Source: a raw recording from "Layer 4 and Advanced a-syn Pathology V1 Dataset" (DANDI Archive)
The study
Alpha-synuclein preformed fibrils, which seed Lewy-like aggregates, were injected into mouse primary visual cortex (V1), and neuronal calcium was imaged there in vivo. One set covers layer 4 (Scnn1a-Cre:GCaMP8s mice, 3-6 months after injection), the other an advanced stage (Thy1-jRGECO1a mice, 11-13 months).

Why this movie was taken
It is one of many runs collected to follow V1 activity, here a spontaneous run in live Thy1-jRGECO1a mouse 1160, 13 months after injection. The file does not say whether this mouse got fibrils or was a control. Two-photon imaging of jRGECO1a, a red calcium indicator in excitatory neurons that brightens when they fire; it does not label aggregates. Left: fluorescence, fixed contrast. Right: same field, dF/F above each pixel's 30th percentile, black 0% to white +17%; fine speckle is noise and embossed edges are tissue motion. Raw rate 10 Hz, 4 frames averaged, so 0.4 s per movie frame; 150 frames, 0-59.6 s, an excerpt (raw frames 582-1181 of 3000). Rigidly aligned (shifts up to 2 px), smoothed in time and space, so brief events are blurred; bleaching not corrected. Scale and depth not given; the picture may be rotated or mirrored. The excerpt was not chosen for its content and may be uneventful.

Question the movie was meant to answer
Is there spontaneous calcium activity in this field during the minute shown, and if so where, when and how strong?

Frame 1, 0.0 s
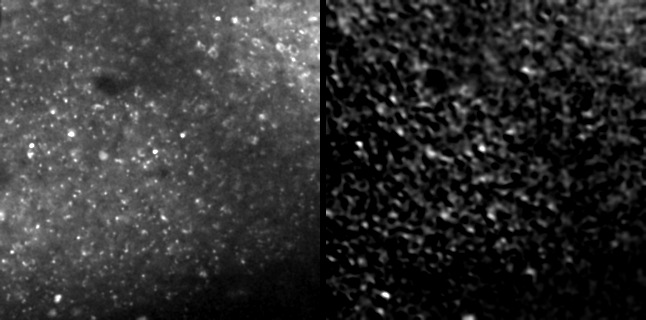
Excitatory neurons of mouse V1 are being watched through jRGECO1a, which brightens when spikes open voltage-gated calcium channels and calcium enters the cytoplasm; pumps and buffers then clear it, so a burst normally appears as a fast rise and a decay over roughly a second. A few cell bodies are recognisable as small rings, cytoplasm filled with indicator around a darker nucleus, mostly in one brighter patch of tissue. The diffuse glow elsewhere is probably neuropil, the mesh of dendrites and axons, and the dark oval gap is probably a blood vessel. The many compact bright puncta need not be active: in other work jRGECO1a accumulates in lysosomes, and ageing neurons carry autofluorescent lipofuscin. They cannot be read as alpha-synuclein aggregates, which are unlabelled.

The run asks whether these neurons fire without a visual stimulus. In other studies such activity comes from recurrent cortical and thalamic input, shaped by arousal, and synuclein pathology can alter it, though this animal's treatment is unknown.

At this moment no neuron is convincingly active. The dF/F signal is scattered speckle without a clear soma or dendrite outline, and the faint haze around the ring-shaped cells is too weak to call neuropil activity from a single frame.

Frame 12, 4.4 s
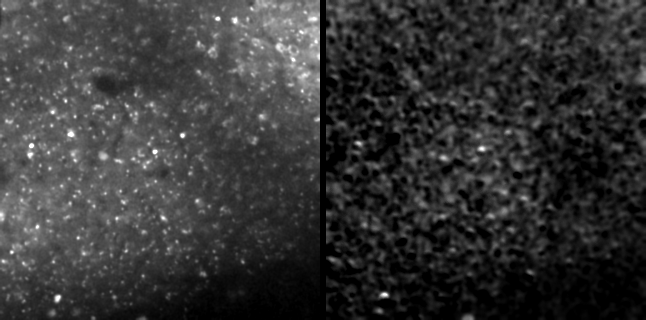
The neuropil in the middle of the field may have become weakly active, but no individual neuron can be said to fire. A diffuse dF/F rise of a few percent spreads across the central tissue at 1.6 s, weakens at 2.4 s, returns more broadly at 2.8 s and has faded by 4.4 s. Loosely synchronous calcium entry into many dendrites and axons would look like this, with no single cell standing out, and in other work cortical neuropil often fluctuates this way at rest. Small focus shifts or changes in brightness could also lift large areas together, so this remains a possibility.

The strongest spots stay on the same compact puncta throughout, and one keeps a dark edge beside it. That fits slight tissue displacement of bright, stable material better than calcium transients, which should rise and decay. The ring-shaped cells show no distinct transient, and the haze around them at the start persists at 0.8 s and then blends into the background.

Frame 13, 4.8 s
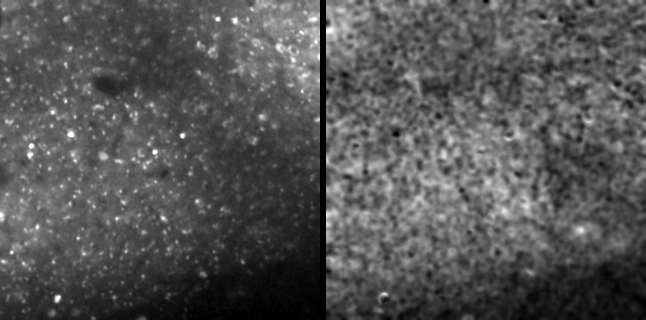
The neuropil of this cortical patch brightens almost everywhere within one 0.4 s step, probably as many dendrites and axons take up calcium together. Fluorescence rises by about 5%, much more widely than in the earlier central haze. The patch holding the ring-shaped cells gains only about half as much, relative to its brightness, as the central tissue, while tissue around the vessel gains nearly as much; the dim areas look flatter mainly because dim tissue is damped in this display. In other work, V1 neuropil fluctuations unrelated to the stimulus are coherent over at least 200 micrometres (PMC5519560), as shared input would produce, but the source is not visible here.

Some of the brightest puncta do not join in, turning into dark spots or crescents instead. A uniform brightness change would lift them too, so that explanation weakens. Their own excess over the surroundings hardly changes, as expected of calcium-insensitive material lying in brighter neuropil. The tissue also slips very slightly sideways, enough for the crescents but not for a field-wide rise.

One compact spot with a soft halo, near the dim corner, stands out from the diffuse rise. It could be a soma or dendrite firing, but its decay must be seen first. The ring-shaped cells show no distinct transient.

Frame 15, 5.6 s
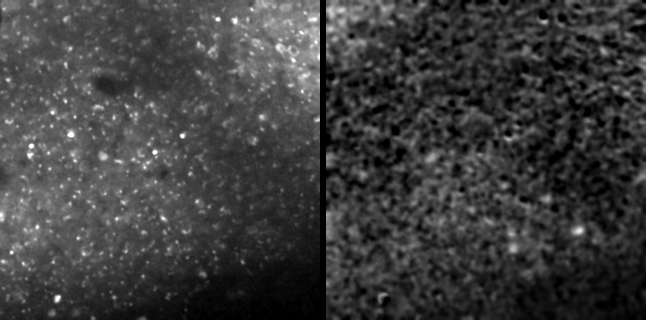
The neuropil's shared signal was brief: it stays high at 5.2 s, then loses more than half of its rise by 5.6 s, lingering slightly in the central and lower tissue. Calcium clearance can account for this speed. After visual responses in Thy1-jRGECO1a mice the indicator falls by half in about 0.11-0.18 s (PMC6181368), so a common input that stops would leave little signal after one or two of these frames. The bright puncta keep their own brightness while the tissue around them falls, which argues against a passing focus shift. Dark puncta and streaked texture around the ring-shaped cells show the tissue is still slightly displaced, enough to emboss edges.

The compact spot near the dim corner is now the best candidate for a single active neuron. It strengthens at 5.2 s, reaching roughly 25% above its surroundings, and stays bright as the neuropil dims, without the paired dark edge of a displaced punctum, as expected if a soma or dendrite is still holding calcium after a burst. Two weaker spots emerge nearby at 5.6 s, perhaps other cells or processes, although the falling background may only have unmasked them. The ring-shaped cells still show no clear transient.

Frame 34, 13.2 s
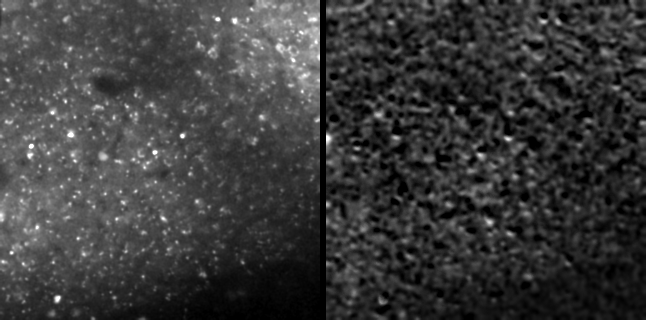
The compact spot near the dim corner now behaves like a real calcium transient. It has fallen to less than half by 6.0 s, is faint in the same place at 6.8 s and lost by 8.0 s, which fits calcium clearance after a burst in a soma or dendrite. Its two weaker neighbours are gone by 6.8 s, so they remain uncertain.

The neuropil then becomes active again. A weak rise at 7.2-8.4 s is followed by a broader one that builds from 9.6 s in the central tissue and toward the ring-shaped cells, peaks almost everywhere at 10.8 s and declines slowly, still well above its trough at 12.0 s and rising once more at 12.8 s. This episode lasts several seconds, longer than the first, as repeated or sustained shared input would produce.

A second candidate neuron or process, on the side of the field beyond the vessel, appears at 10.8 s, peaks at 11.6 s more than 10% above its surroundings, fades at 12.4-12.8 s and is nearly gone at 13.2 s. It lies on a bright punctum, but it swells and fades without a dark partner while neighbouring puncta only show paired edges, so a calcium transient is the better reading. A bright spot at the field margin at 13.2 s may be an alignment effect.

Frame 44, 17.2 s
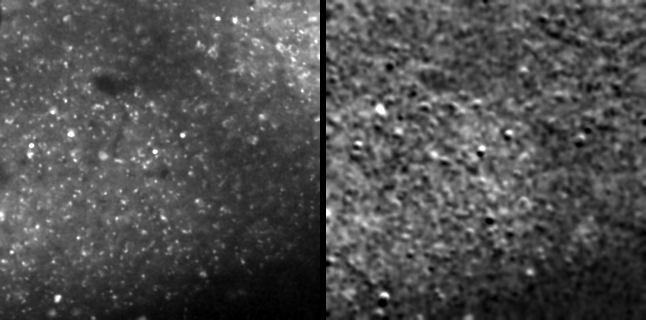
One small neuron or process on the near side of the vessel's surrounding tissue probably takes up calcium for about two seconds. It emerges at 14.4 s with a soft halo near the field margin, is strongest at 14.8-15.2 s, fades through 15.6-16.0 s and is lost by 16.4 s. A fast onset and gradual decay fit a burst and calcium clearance, although the spot lies on or close to a bright punctum and the tissue slips slightly as it fades.

The second candidate from 11.6 s lights up again: it is absent at 15.2 s, strong at 16.0 s, weaker at 16.4 s and strong at 17.2 s. Neighbouring puncta brighten alongside it, two with dark edges by 17.2 s, so displacement contributes, but its surge is larger than a sideways slip explains. Repeated bursts at one soma or process are therefore the better reading.

The neuropil stays quiet apart from slight rises at 14.4 and 16.0 s, then brightens widely between 16.4 and 17.2 s, by about 5% in the central tissue and toward the margin and about half that around the ring-shaped cells. The slip of the tissue comes earlier, around 15.6-16.0 s, and the field then holds its new position while the neuropil rises. This third broad episode therefore supports recurring shared input. The ring-shaped cells show no clear transient.

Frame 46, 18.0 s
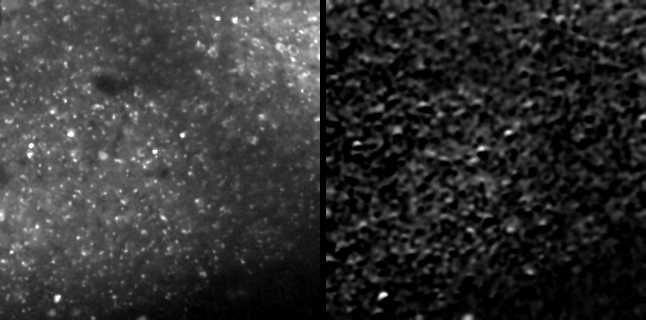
The neuropil's third broad signal stops as suddenly as the first, as it would when a shared input ends. It holds its level at 17.6 s, loses most of its rise by 18.0 s across almost the whole field, including the tissue around the vessel, and is still sinking then. Calcium clearance is fast enough for this: jRGECO1a in Thy1 mice halves its signal in under 0.2 s (PMC6181368), so these frames spread the fall rather than reveal its true speed. The bright puncta barely dim with it, although a general brightness change or a focus shift should have altered them too.

The second candidate beyond the vessel stays bright through 17.6 s and fades in the same step. Its firing may follow the same input as the neuropil; being bright only together with the neuropil is not evidence of displacement. Several puncta still carry bright and dark edges at 18.0 s, from the small sideways offset.

Near the dim corner, a soft, soma-sized patch becomes slightly clearer and ring-like at 17.6 s, then is lost. It may be a weakly active cell body, but it falls with everything else. A compact spot nearby fades but remains faintly visible, which is more compatible with residual calcium.

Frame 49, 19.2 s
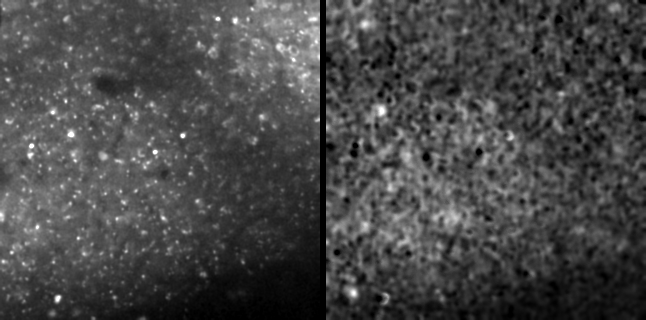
The neuropil probably starts a fourth shared calcium episode, this time with a slower and more localised onset. It is at its quietest at 18.4 s, rises at 18.8 s mainly in the lower and central tissue, then brightens almost everywhere by 19.2 s. The central tissue gains about 6%, the tissue beside the vessel nearly as much, and the patch with the ring-shaped cells about half. Such a build-up fits dendrites and axons recruited over several hundred milliseconds. Many bright puncta stay as round dark holes, as calcium-insensitive material, probably lysosomal or lipofuscin, would in brighter surroundings. A slight sideways slip removes the edge pattern of 18.4 s but does not change the puncta's own brightness, so focus has probably held.

Three compact spots are candidates for active somata or dendrites. One near the lower margin appears sharply at 18.8 s, about 15% above its surroundings, and holds at 19.2 s. Of two on opposite sides of the vessel's level, strong only at 19.2 s, one is new and the other, on a bright punctum, is the site beyond the vessel that lit up at 11.6 and 16.0-17.6 s. None has yet shown decay. The ring-shaped cells show no distinct transient.

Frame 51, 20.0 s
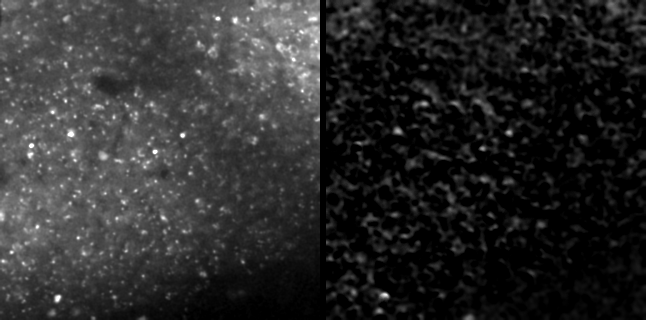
The neuropil's fourth shared signal ends within about 0.8 s, probably as calcium clears from dendrites and axons. It passes through an intermediate level at 19.6 s, staying highest in the central and lower tissue where it began. By 20.0 s much of the tissue sits at or below its 30th-percentile baseline, as quieter neuropil allows. The tissue slips slightly sideways: the puncta that were round dark holes stretch and gain bright edges, and the bright fleck near the lower margin at 20.0 s is the edge of a very bright punctum. The puncta's own brightness stays constant, so the neuropil fall does not need a focus shift.

Two of the three compact candidates now show the decay of a calcium transient. The one near the lower margin halves between 19.2 and 19.6 s and lingers faintly at 20.0 s while the neuropil empties. The new one on the vessel's side of the field is still strong at 19.6 s and almost gone at 20.0 s. Both fit brief firing in a soma or dendrite. The site beyond the vessel weakens over the same frames. A soft, soma-sized patch below the vessel's level behaves likewise. The ring-shaped cells show no distinct transient.

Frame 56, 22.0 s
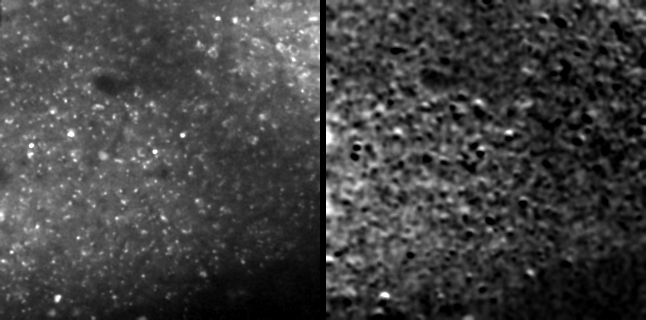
The neuropil passes through its quietest state so far and then brightens again, probably from renewed calcium entry into many dendrites and axons. dF/F falls further until 20.4-20.8 s, leaving most tissue at or below baseline. It recovers slightly at 21.2 s, jumps by 21.6 s and is still climbing at 22.0 s. The rise is strongest toward the side margin, nearly 9%, about 6-7% in the central and lower tissue, and weaker around the vessel, near the ring-shaped cells and in the dim corner. A rise this uneven suits input that recruits some tissue more than other tissue.

Movement of the imaging plane is a poor explanation. Bright puncta become dark holes, but only because the tissue around them brightens while they do not. The thin dark streak below the vessel, perhaps a capillary, keeps its contrast in the fluorescence image. The brightest strip, at the margin itself, may be an alignment effect.

No individual neuron shows a clear transient. Several compact spots persist through the trough on or beside bright puncta, better explained by displacement than by firing.

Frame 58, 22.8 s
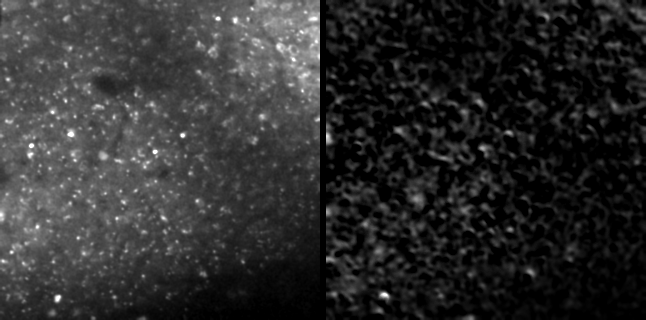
The neuropil's fifth broad signal ends in about 0.8 s, probably through calcium clearance from dendrites and axons. Most of the fall occurs by 22.4 s, and by 22.8 s much of the tissue is near or below baseline, with weak signal lingering in the central and lower tissue. That residue fits slower clearance, or continued weak input, where the rise was strong. The bright puncta dim far less than the tissue around them, and the thin dark streak below the vessel, perhaps a capillary, stays visible throughout, so there is no sign that the imaging plane left and returned.

One soft, roughly soma-sized patch in the central tissue below the vessel stands out at 22.8 s while its surroundings dim, without an obvious punctum edge. It may be a cell body taking up calcium, but one frame cannot establish a transient. A short bright line nearby, flanked by a dark band, is better explained by displacement than by an active dendrite. The ring-shaped cells show no clear transient.

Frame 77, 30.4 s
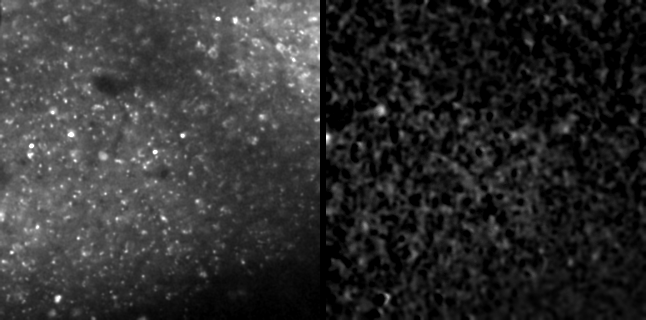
The neuropil passes through two broad calcium episodes separated by deep troughs. It sinks below baseline almost everywhere at 25.2 s, rises from 26.0 s to a field-wide peak at 27.2 s, empties again by 28.4 s, and rises once more across most tissue at 29.2-30.0 s, strongest in the central, lower and margin tissue, before fading at 30.4 s. Each rise adds 5-7% there and 3% or less around the ring-shaped cells. Bright, streaked puncta mark the troughs and round dark holes the rises because the tissue around them changes. A sideways slip around 25-26 s helps emboss the edges, and a small focus change then cannot be excluded, since the puncta brighten slightly in the 27.2 s rise.

Near the dim corner, a soft patch without paired edges peaks at 24.0-24.4 s and is gone by 25.2 s. It lies where the first clear single-site transient occurred, so the same soma or dendrite may have fired again, weakly. The central patch of 22.8 s strengthens at 23.2 s and fades by 24.0-24.8 s, a plausible brief soma transient. The short line beside it persists through the troughs, supporting displacement. At 30.4 s a longer, fainter line there could be a dendrite. The site beyond the vessel brightens again at 30.0-30.4 s, about 6-7% above its surroundings.

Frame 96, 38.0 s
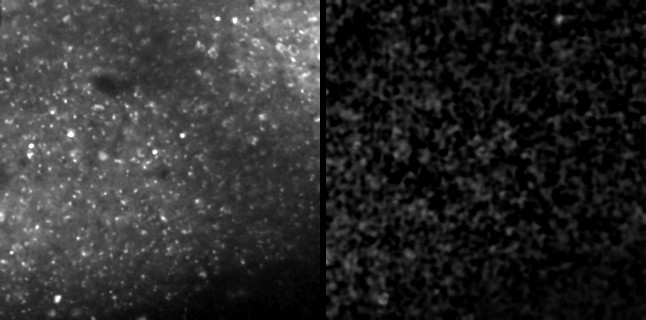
One neuron or process beyond the vessel is probably firing repeatedly. The compact candidate there is bright at 30.4 s, lost in the raised neuropil at 31.6 s and absent at 32.8 s; it returns at 34.0-34.4 s, is missing at 35.6 s, returns about as strongly at 36.4 s, is weaker at 36.8 s, and is gone by 38.0 s. At 34.4 s it has no clear dark partner and similar puncta stay unlit, so displacement is a poor explanation, although the site overlies a bright punctum.

A short, spindle-shaped streak in the central-to-lower tissue at 35.6-36.0 s, without a dark flank, may be a dendrite taking up calcium. It is absent at 34.4 and 36.8 s, so it lasted about a second.

The neuropil peaks almost everywhere at 31.6 s, falls below baseline by 32.4 s, rises partway at 34.0 s, empties at 34.8 s and brightens broadly again at 36.0 s, by about 5% in the central tissue. From 37.2 to 38.0 s it stays low and steady. Shared input to dendrites and axons that starts and stops every two seconds or so would look like this. The spot near the ring-shaped cells at 38.0 s lies on a bright punctum, so it is not yet evidence of firing.

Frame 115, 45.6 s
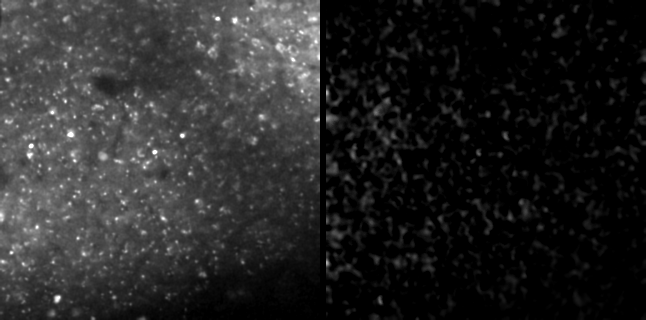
The neuropil rests for a few seconds and then gives another broad calcium episode. It is low and steady at 38.4-39.6 s, with modest signal mainly in the lower tissue, rises around the vessel's level at 40.0 s, empties by 41.2 s and then brightens across most of the field to a peak at 42.4 s. That rise is about 5-6% in the central and lower tissue, as large as the earlier episodes, and weakest around the ring-shaped cells. It falls by 43.2 s, and almost everywhere is below baseline at 44.0-44.4 s, with only partial recovery by 45.6 s. Fluorescence has been drifting down slowly through the run, so late troughs look emptier than early ones and cannot be read as neuronal silence.

One soft spot, between the vessel and the far margin and over no obvious bright punctum, now shows a resolved transient. It appears at 40.0 s, reaches about 12% above its surroundings at 40.4 s, halves by 40.8 s and is gone by 41.6 s, as expected for a soma or dendrite clearing calcium after a burst. It brightens again, more weakly, at 42.4 s. A second spot farther toward the ring-shaped cells' side flashes only at 40.0 s, beside a bright punctum. Another near the dim corner stands out at 38.8-39.2 s and is gone by 40.4 s. The ring-shaped cells show no clear transient.

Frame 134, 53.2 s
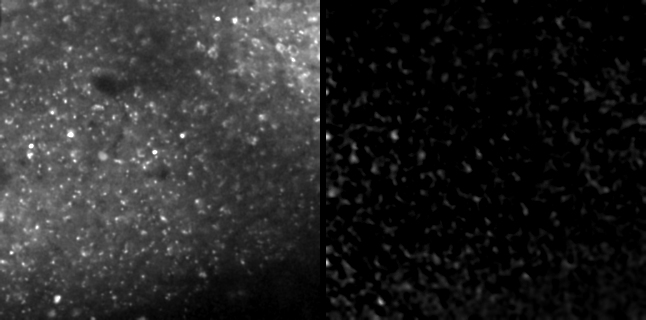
The neuropil keeps cycling between brief widespread signal and troughs. It rises at 46.0 s and more strongly at 47.2 s, mainly toward the vessel-side margin and in the lower tissue, and drops to a deep trough at 48.0-48.8 s. At 49.6 s it spreads again, strongest toward that margin, with another band reaching the tissue below the ring-shaped cells. It collapses by 50.4 s, rises at 51.6 s and weakens through 53.2 s. These rises reach lower display levels than earlier ones because fluorescence has drifted down, but the steps at 49.6 and 51.6 s are still about 5% in the central tissue. Recurring shared input to dendrites and axons could produce this, and troughs that arrive within a second are within the speed at which jRGECO1a reports calcium clearance.

A soft, roughly soma-sized spot near that margin appears at 46.8-47.2 s and again at 51.2-52.0 s in the same place, reaching about 11% above its surroundings the second time and absent in the troughs. It overlies no obvious bright punctum, so it is probably an active cell or process. The site beyond the vessel brightens weakly at 46.0 s. The compact spots that persist from 50.8 to 53.2 s lie on bright puncta and look more like displacement. The ring-shaped cells show no clear transient.

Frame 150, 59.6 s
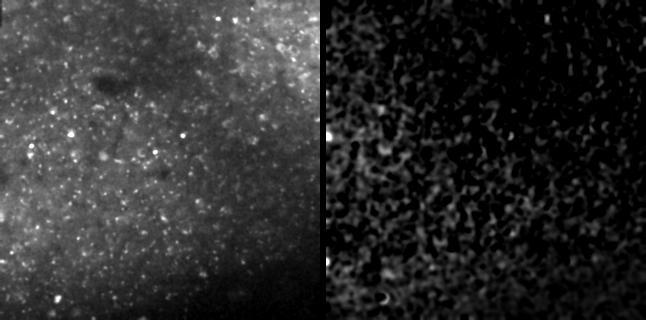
Two sites give the clearest calcium transients of these seconds. The site beyond the vessel, active repeatedly since 11.6 s, now flares most strongly: it rises at 53.6 s, stands nearly 20% above its surroundings at 54.0 s, is lower at 54.4 s and gone by 54.8 s, then brightens again at 58.8-59.6 s. It overlies a bright punctum, but other bright puncta do not flare with it, so firing of one soma or process is much the best explanation.

A soft spot roughly midway between the vessel and the ring-shaped cells, where the 40.4 s transient occurred, is strong at 55.2-55.6 s, dips at 56.0 s, peaks again at 56.8 s about 12% above its surroundings and is gone by 57.6 s. Two bursts in quick succession at one cell or dendrite, over no obvious bright punctum, fit this. The margin spot of 51.6 s also lights up again at 55.2-55.6 s.

The neuropil rises broadly at 53.6-54.0 and 55.2 s, sinks to the emptiest trough at 57.6 s and returns at 59.2-59.6 s, mainly on the vessel's side and in the lower tissue. Puncta change to bright slivers or crescents as their surroundings vary and the tissue slips slightly.

Overall, spontaneous activity is present: a few single sites fire repeatedly amid weak, recurrent neuropil signals. The ring-shaped cells never show a convincing transient.

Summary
Excitatory V1 neurons report spiking here through jRGECO1a: calcium enters during firing, then pumps and buffers clear it. The neuropil brightened broadly about twenty times in the minute, usually by about 5-7% from the preceding trough, with the largest rises near 5.2, 10.8, 17.2, 19.2 and 42.4 s and no long quiet period. Fluorescence drifted down by about 5-6% over the run, which only makes late rises look weaker. Shared calcium entry into many dendrites and axons explains these swings best. Bright puncta kept almost the same excess brightness, changing by about 1% while the tissue around them changed by about 6%, and the small sideways slips of the tissue did not track the swings. A general brightness change would scale the puncta too. A minor axial contribution cannot be excluded. Falls within a second are not too fast: jRGECO1a in Thy1 mice halves its signal in under 0.2 s (PMC6181368).

Against this background a few compact sites, probably somata or dendrites, brightened for one or two seconds. One beyond the vessel did so repeatedly (11.6, 16.0-17.6, 30.0, 34.4, 36.4, 54.0 and 59.2 s). Others lay midway between the vessel and the ring-shaped cells (40.4, 55.2-57.2 s), near the dim corner (5.2 s), near the lower margin (18.8 s) and near the vessel-side margin (51.6, 55.4 s). The ring-shaped cell bodies showed no convincing transient.

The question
Yes: spontaneous activity is present, but sparse and mostly weak. The best single-site evidence is the dim-corner spot (4.8-6.8 s, roughly 25% above its surroundings), the site beyond the vessel (nearly 20% at 54.0 s) and the midway site (about 12%, twice). The site beyond the vessel overlies a bright punctum, but about 130 other puncta do not flare with it. Smoothing prevents reading true amplitudes or spike numbers. The neuropil signal is widespread and is weakest, about half as large relative to brightness, around the ring-shaped cells. The vessel's lumen follows it too, so part is scattered or out-of-plane light. Troughs such as 20.4 and 57.6 s do not prove silence, because the baseline is each pixel's own 30th percentile.

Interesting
This field is quiet compared with another spontaneous run from the same mouse, where the same criterion finds 192 brief single-site events against 11 here. That run also has larger movements, and downward events, a guide to false positives, number 17 there and 4 here. The indicator can therefore report many events in this animal; depth, expression, arousal or local pathology could explain the difference. Confidence is high that this field is sparser, low on cause. In other work cortical fibril pathology raised spontaneous activity (PMC8643497), but this mouse's treatment is unknown. Matched depths, pupil recording and phospho-synuclein staining would help.

The ring-shaped neurons stay inactive while neuropil fluctuates. They may fire rarely, or the neuropil signal may come from axons and dendrites of cells elsewhere; V1 neuropil is more coherent than its neurons (PMC5519560). Confidence is moderate that they lack large transients, low on cause. Longer runs with visual stimuli, or targeted patch recording, would test whether they can respond.

Bright, compact puncta are abundant and do not follow the neuropil. They may be lysosomal jRGECO1a, known from mouse V1 (PMC4846379), or lipofuscin, which would matter in an aged brain. Confidence is high that most are insensitive to these calcium changes, low on identity. Spectral imaging, unlabelled littermates, and lysosomal staining of the same tissue would separate the possibilities.

